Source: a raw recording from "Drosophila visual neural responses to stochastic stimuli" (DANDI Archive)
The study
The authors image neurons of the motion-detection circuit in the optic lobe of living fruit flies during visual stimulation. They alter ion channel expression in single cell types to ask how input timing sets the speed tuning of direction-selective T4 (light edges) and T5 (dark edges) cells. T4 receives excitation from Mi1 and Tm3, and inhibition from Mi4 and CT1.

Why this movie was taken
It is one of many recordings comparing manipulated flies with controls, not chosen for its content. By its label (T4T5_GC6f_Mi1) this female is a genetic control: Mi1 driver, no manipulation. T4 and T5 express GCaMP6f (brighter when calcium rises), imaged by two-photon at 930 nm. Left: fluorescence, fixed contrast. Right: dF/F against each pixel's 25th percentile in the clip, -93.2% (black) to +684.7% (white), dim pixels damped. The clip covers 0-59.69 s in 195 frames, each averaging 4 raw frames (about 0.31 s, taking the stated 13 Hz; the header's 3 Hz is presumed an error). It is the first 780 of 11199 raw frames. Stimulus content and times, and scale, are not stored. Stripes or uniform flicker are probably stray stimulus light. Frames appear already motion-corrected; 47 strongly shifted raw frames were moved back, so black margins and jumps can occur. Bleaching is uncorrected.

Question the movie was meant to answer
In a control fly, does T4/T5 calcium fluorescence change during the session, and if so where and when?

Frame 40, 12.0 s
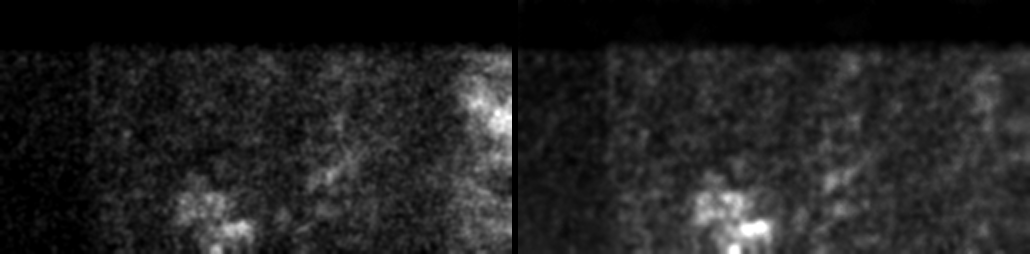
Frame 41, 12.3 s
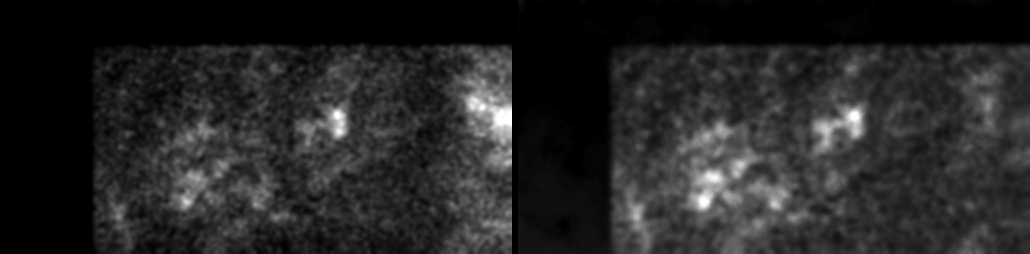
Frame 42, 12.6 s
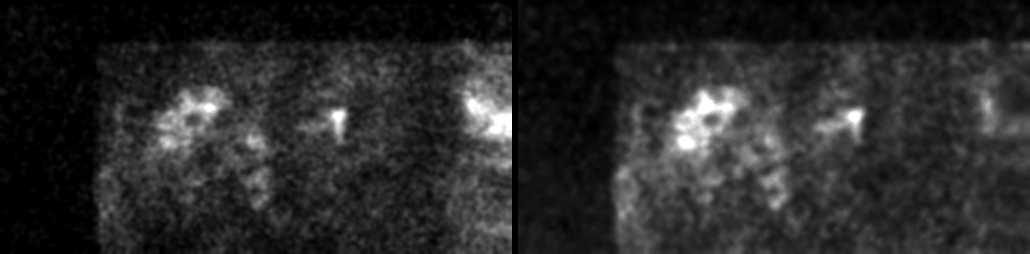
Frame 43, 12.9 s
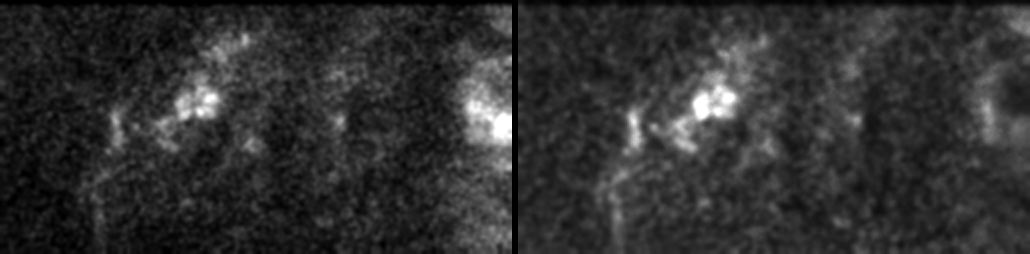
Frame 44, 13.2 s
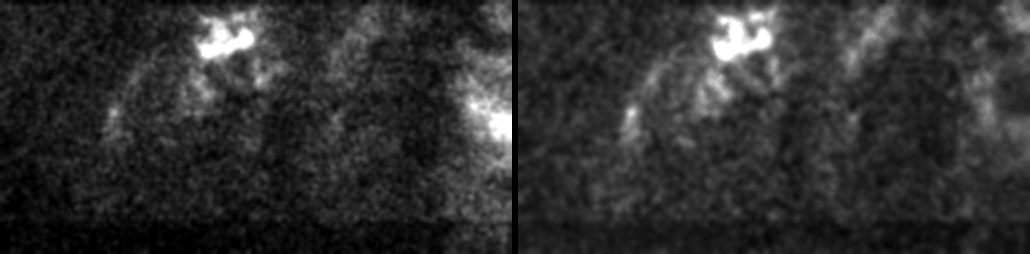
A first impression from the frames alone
A repeated 12.3 s cadence links strong sweep, weak sweep and fibre-only event. Onsets in the notes form two matching series. The first is 11.7 s (strong sweep), 24.0 s (weak sweep, same direction) and 36.3 s (oblique fibres only). The second is 32.6 s (strong), 44.9 s (weak) and 57.2 s (fibres only). Steps within each series are about 12.3 s and the series are about 20.9 s apart, within one 0.31 s frame. The notes treat the fibre events as isolated, but they may be the third step of one stimulus order. One reading is an edge direction rotating step by step, so the response falls from preferred to oblique to off-axis, where only axons of other subtypes passing through the field are active. That competes with the edge-polarity explanation for the half-strength sweeps. Sweep 2 recruiting mainly band 1 fits a rotation, but sweep 4 keeping two bands does not fit so neatly. With few events and onsets that depend on which end is entered, coincidence is possible.

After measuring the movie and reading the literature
A 12-second stimulus clock, not a rotating edge
The repeated 12-second spacing in this fly's motion neurons recurs in all six flies checked and is most likely the timing of a visual test, a light edge then a dark edge one way and then both the opposite way, while the faint fibre flashes are probably, but not provably, axons of cells viewing places just outside the imaged field.

Two limits come first: there is no stimulus log, and only the first minute of each session can be seen. Polarity, direction and fibre identity are therefore inferred.

T4 and T5 cells carry a map of visual space, so one edge crossing the fly's view should light up the lobula plate as a travelling wave. This clip shows four such waves and two brief flashes in oblique fibres. The first reader noticed steps of 12.3 and 20.9 s and suggested a rotating edge.

The 12.3 s step is real. Wave 2 repeats wave 1 with the same direction and speed 12.1 s later, and wave 4 repeats wave 3 after 12.3 s. The step recurs in 6 of 6 flies, always with waves 3 and 4 opposite to 1 and 2, though some fits are poor; cross-fly correlation is 0.46 against a shuffled 99.9% limit of 0.22. The 20.9 s step is not a true interval: it runs from 19.4 to 22.5 s across the field.

Stray light suggests what was shown. The darkest pixels are brighter after waves 1 and 3 in 24 of 24 plateau comparisons across six flies. The brightest pixels fall in 6 of 24, mostly in one fly, so focus or bleaching also acts. The simplest order is light edge, dark edge, then both in the opposite direction, then another light epoch. The weak waves are thus probably dark-edge responses, though in other flies the weak-to-strong ratio reaches 0.98, so adaptation may add to it. That the last epoch returns to the first direction is clear in only one fly.

Both fibre flashes fall in light epochs, so they belong to the order but are not a fading third response. Extending waves 1 and 3 to the flash times gives similar off-field positions, about 550 and 570-595 pixels, beyond the edge at 254. This is two events in one fly, and the response expected at 8-10.8 s was not clearly seen (3.9 and 2.2 sd). Across six flies, fibre-side regions passed 5 sd in 12 of 24 held-out light tests, 0 of 24 dark tests and 1 of 48 controls. That suits T4 axons, which reach the lobula plate from the medulla, but half the light tests failed. A 2-pixel shift at 37 s is a weak rival; it persists while the fibres fade.

Four-frame averaging limits timing to 0.31 s and registration adds margins; neither makes sloped waves at shared times. Starting T4/T5 recordings with ON and OFF edges is published practice (PMC13211874). The source paper could not be opened. Interest is low, though the recovered order could help anyone reusing these recordings.

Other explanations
R1. Direction rotating step by step, about 0.04. For: strong -> weak -> fibres. Against: S1 and S2 share a slope (S3 and S4 within about 5%), directions are opposite between pairs in 6 of 6 flies, and background polarity alternates in 6 of 6. A small angle change hidden by one imaging plane is not excluded.

R2. Coincidence of spontaneous events, <0.01 for the sweeps (p=0.0005). For the exact 12.3 s fibre step, coincidence of field edge and fibre position is my reading.

R3. Weak sweeps from adaptation or bleaching, about 0.05 as main cause. For: the weak one is always second; in other flies the ratio is often near 1 (0.56 to 0.98), so polarity alone does not give half strength. Against: S3 recovers to S1 height in this movie (184 vs 191 units). A contribution is possible.

R4. Fibres brought into view by motion, about 0.12. For: at 37 s the frame has moved about 1.9 displayed px from just before, and after 58 s by 3 px. Against: the 37 s shift persists (2.1 px) while the fibres fade, and there is none (0.1 px) during the 58 s event; similar times in 3 and 4 of 5 other flies.

R5. Background steps are out-of-focus calcium, about 0.1. For: brightest pixels sometimes fall. Against: darkest pixels rise in 24 of 24 comparisons, more than the brightest in 21 of 24. The cadence would stand even so.

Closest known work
PMC13211874 (opened, passages read), the nearest. Same: T4/T5 recordings 'always started' with ON and OFF edges in four directions, used to identify T4 and T5 terminals. Different: another lab, 20 deg/s, four directions; no 12 s timing or passing-fibre events in the passages read. Left as new: only this dataset's epoch timing, and a tentative light-only response in passing fibres.

PMC6797552 (opened, passages read). Same: T4 axons run from medulla to lobula plate in chiasm bundles, T5 come from the lobula. Different: anatomy only.

PMC5047565 (opened, passages read). Same: T4/T5 terminals form a topographic map by direction. Different: gratings.

PMC5582866 (abstract only, not opened). Same: T4 prefers light, T5 dark, four cardinal subtypes. Different: local apparent motion.

PMC5737883 (opened, passages read). T4 and T5 dendrites with reverse-phi; not a match.

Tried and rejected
A fixed 20.9 s interval: rejected, 19.4 to 22.5 s with position. Whole-frame correlation at 48.3 s in the main movie: uninformative, margins and plane shifts dominate; autocorrelation there is 0.06, since only the last seconds contribute. Automatic fibre onsets in other flies: unreliable, several fall at window edges. Fibre response to light A in the main movie: not established, 3.9 and 2.2 sd. Fibre region overlap in the main movie 10%, so the two events mostly use different pixels. other6 shows no 36-38 s event (4.2 sd even in its own defining window). Remaining raw frames: not available.

